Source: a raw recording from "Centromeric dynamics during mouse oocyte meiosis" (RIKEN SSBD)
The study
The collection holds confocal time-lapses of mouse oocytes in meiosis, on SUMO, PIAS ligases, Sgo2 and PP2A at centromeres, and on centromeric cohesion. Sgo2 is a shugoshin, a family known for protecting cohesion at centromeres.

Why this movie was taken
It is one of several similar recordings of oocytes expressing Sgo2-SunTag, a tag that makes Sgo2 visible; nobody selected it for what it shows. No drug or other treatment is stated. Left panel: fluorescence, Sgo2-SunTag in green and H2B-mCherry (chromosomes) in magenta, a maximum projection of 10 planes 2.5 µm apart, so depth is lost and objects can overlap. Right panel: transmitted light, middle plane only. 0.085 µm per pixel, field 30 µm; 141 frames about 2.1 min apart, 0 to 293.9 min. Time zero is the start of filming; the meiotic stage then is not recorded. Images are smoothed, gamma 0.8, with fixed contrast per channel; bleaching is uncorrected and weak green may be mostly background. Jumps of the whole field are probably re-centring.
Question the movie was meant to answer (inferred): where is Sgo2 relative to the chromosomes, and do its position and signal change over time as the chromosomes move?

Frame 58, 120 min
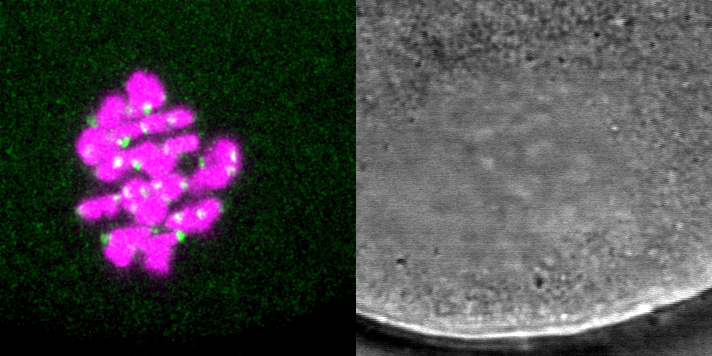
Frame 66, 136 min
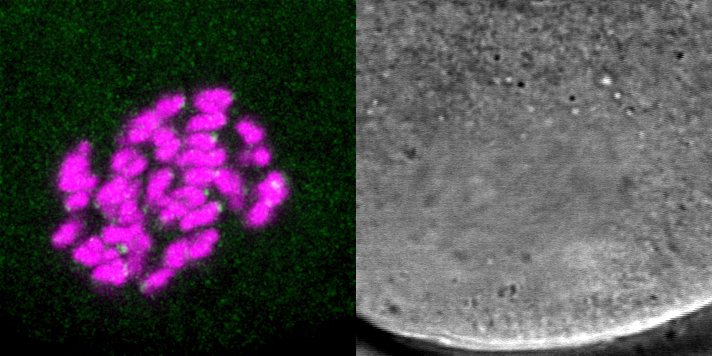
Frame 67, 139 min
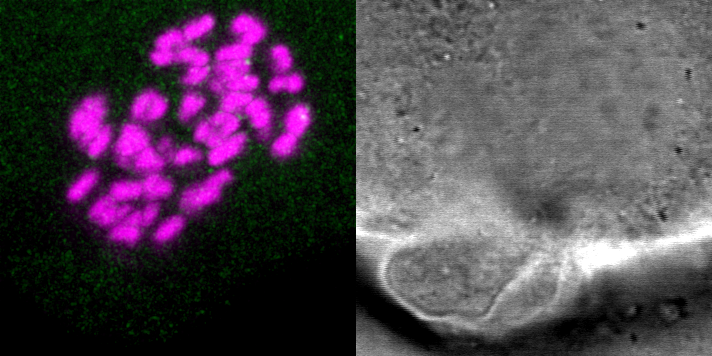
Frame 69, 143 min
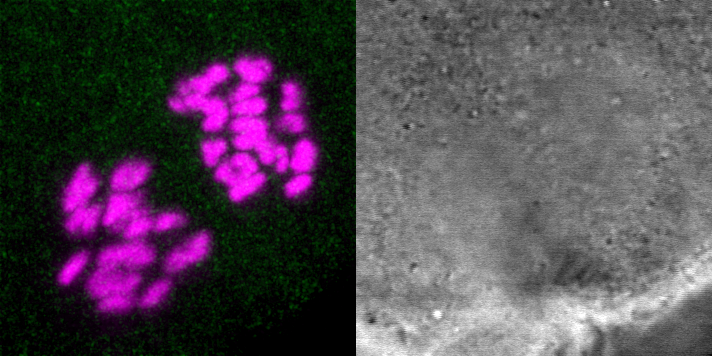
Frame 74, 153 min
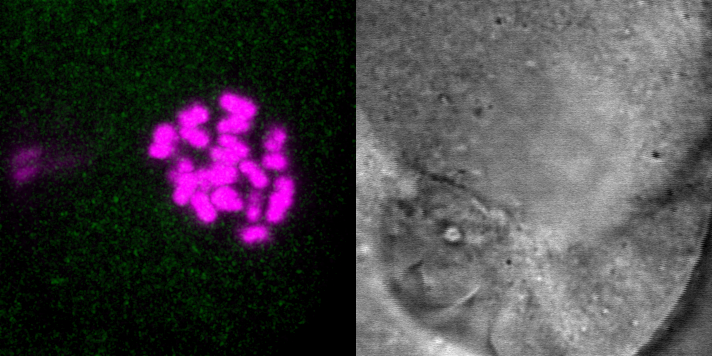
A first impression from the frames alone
Sgo2 is lost after the homologues part, not before. Seen: bivalents have already split at 134 min while bright Sgo2 foci still mark several chromosome tips. Most foci are faint at 136-139 min and undetectable on both sets by 143 min. Known: endogenous Sgo2 is reported to fall at exit from meiosis I. Inference: arm-cohesin cleavage comes before the collapse of visible Sgo2, so removal is probably a consequence of anaphase entry (degradation, dephosphorylation or loss of kinase-dependent docking) and not its trigger. The loss takes only 2-4 frames, far faster than bleaching.

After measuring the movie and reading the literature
Shugoshin leaves centromeres while paired chromosomes separate
In two mouse eggs followed through the whole first division, the protective protein Sgo2 was still visible at centromeres as paired chromosomes began to separate and was gone within about ten minutes, as published work already describes.

Two limits come first. The movie cannot show why Sgo2 goes, because total Sgo2, separase and cohesin are not measured. And 'not before' fails as an absolute: some measures drift down before the split.

Sgo2 protects the cohesin holding sister chromatids together at centromeres when separase cuts arm cohesin at anaphase I. The first reader saw Sgo2 foci persist as homologues part, then vanish.

In L12 the bivalents look intact until frame 64 (132 min) and are clearly split at 65, when bright foci still mark several chromosome tips. Foci above threshold number 34, 31, 19, 6 and 0 over frames 64 to 68, against fewer than one in control areas. Half-loss comes about two minutes after the first clear split. 'After' is thus slightly too strong: the collapse runs alongside early separation.

L3 repeats it: 31, 30, 29, 10, 2, 1 and 0 foci over frames 58 to 64, with homologues parting at 59 to 60. So 2 of 2 oocytes with a full course agree. L17 starts in early anaphase and fits (14 foci to 1 by frame 4). L15 cannot be tested, and its brightest foci fade before or at the clear split, partly against.

It is not bleaching: in L12 green rises for a hundred minutes and returns in meiosis II. Projection and coarse planes cause flicker and blur the order by about a frame, but do not empty a set still sharp in red.

Against the title, integrated green falls by about 1 to 1.5% per minute over the last ten frames before the split in both oocytes, and the foci-only sum does so in L12 but not significantly in L3. Focus height and number stay steady. A small early loss is possible; an early loss of the bulk is not.

The best explanation, by inference from the literature, is APC/C-driven destruction, perhaps with loss of kinase-dependent docking. Foci dispersed into an oocyte would be invisible, so degradation is not shown, and order alone does not prove that removal is a consequence of anaphase.

This is known. The nearest paper opened shows an SGO2 reporter destroyed in anaphase I through KEN and D-box motifs, after securin and cyclin B1, with stabilising mutations leaving polar body extrusion unchanged (PMC12017502). Endogenous Sgo2 is described as displaced at meiosis I exit and recruited again (PMC12436617). The likely source, Ding et al. 2018, could not be opened; I recall, untested, that absent shugoshin after anaphase I was its premise. What is left is two-minute timing in two oocytes with tagged Sgo2. The observation is sound; the interest is low.

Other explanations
1. Dephosphorylation or lost docking without degradation. For: only foci are seen; Bub1 and Mps1 activities are needed for localisation (PMC5612927, abstract only). Against: published degron mutants are stabilised. About 20% as sole cause; a contribution is likely.
2. A modest decline starts before separation. For: falling integral in L12 and L3, foci-only sum in L12, L15's brightest foci. Against: focus number and height steady in L12 and L3, foci-only sum steady in L3; overlap and plate shape affect the integral. About 40% that a decline of 10-20% is real; under 5% that the bulk precedes the split in L12 or L3.
3. Bleaching. Against: signal rises for 100 min in L12 and returns in meiosis II. Under 1%.
4. Maximum projection, 2.5 um z-step or field shift. Planes between foci give frame-to-frame flicker, and tilt or overlap could hide the first split, so the order is uncertain by about one frame; but they cannot remove about 30 foci from a set still sharp in red, in two oocytes. Under 3% for the main effect.
5. Smoothing, gamma or clipping. They compress the plateau and may hide an early decline, but cannot create the loss. Under 1%.

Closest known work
Nearest: PMC12017502 (passages opened): SGO2 reporter in mouse oocytes degraded in anaphase I, after securin and cyclin B1 begin to fall, via KEN/D-box. Same system and conclusion, with mutants. Left as new: only the timing of centromeric foci against homologue separation in 2 oocytes.
PMC12436617 (passages opened): most endogenous Sgo2 is displaced from pericentromeres at meiosis I exit and recruited again into metaphase II, citing Gryaznova 2021 and Mengoli 2021. Same pattern, as background.
PMC2652116 (passages opened): male mouse meiosis, SGOL2 disappears from centromeres at telophase I/early interkinesis and reloads. Differs in sex, fixed cells, later disappearance.
PMC8013787 (passages opened): Sgol2 persists around kinetochores as sisters part at anaphase II onset. Analogous order at the second division.
PMC5457479 (passages opened): live GFP-Sgol2 with H2B-mCherry, removal from arms in meiosis I. Similar imaging, different question.
PMC5612927 (abstract only): Mps1/Bub1-dependent Sgo2 localisation; not opened.

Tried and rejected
A first script with a 21-pixel median filter returned nothing and was replaced. Low-threshold counts misled (60 -> 84 at frame 66, noise and splitting), so a higher threshold with an area-matched control was added. L15 integrated green is erratic (204, 191, 79, 216, 299 over frames 1-5) and its foci barely exceed control, so no rate was taken. L17 has no baseline. A dispersal test using cytoplasmic green was inconclusive. Pre-split trends were tested in three windows and four measures without multiple-testing correction.

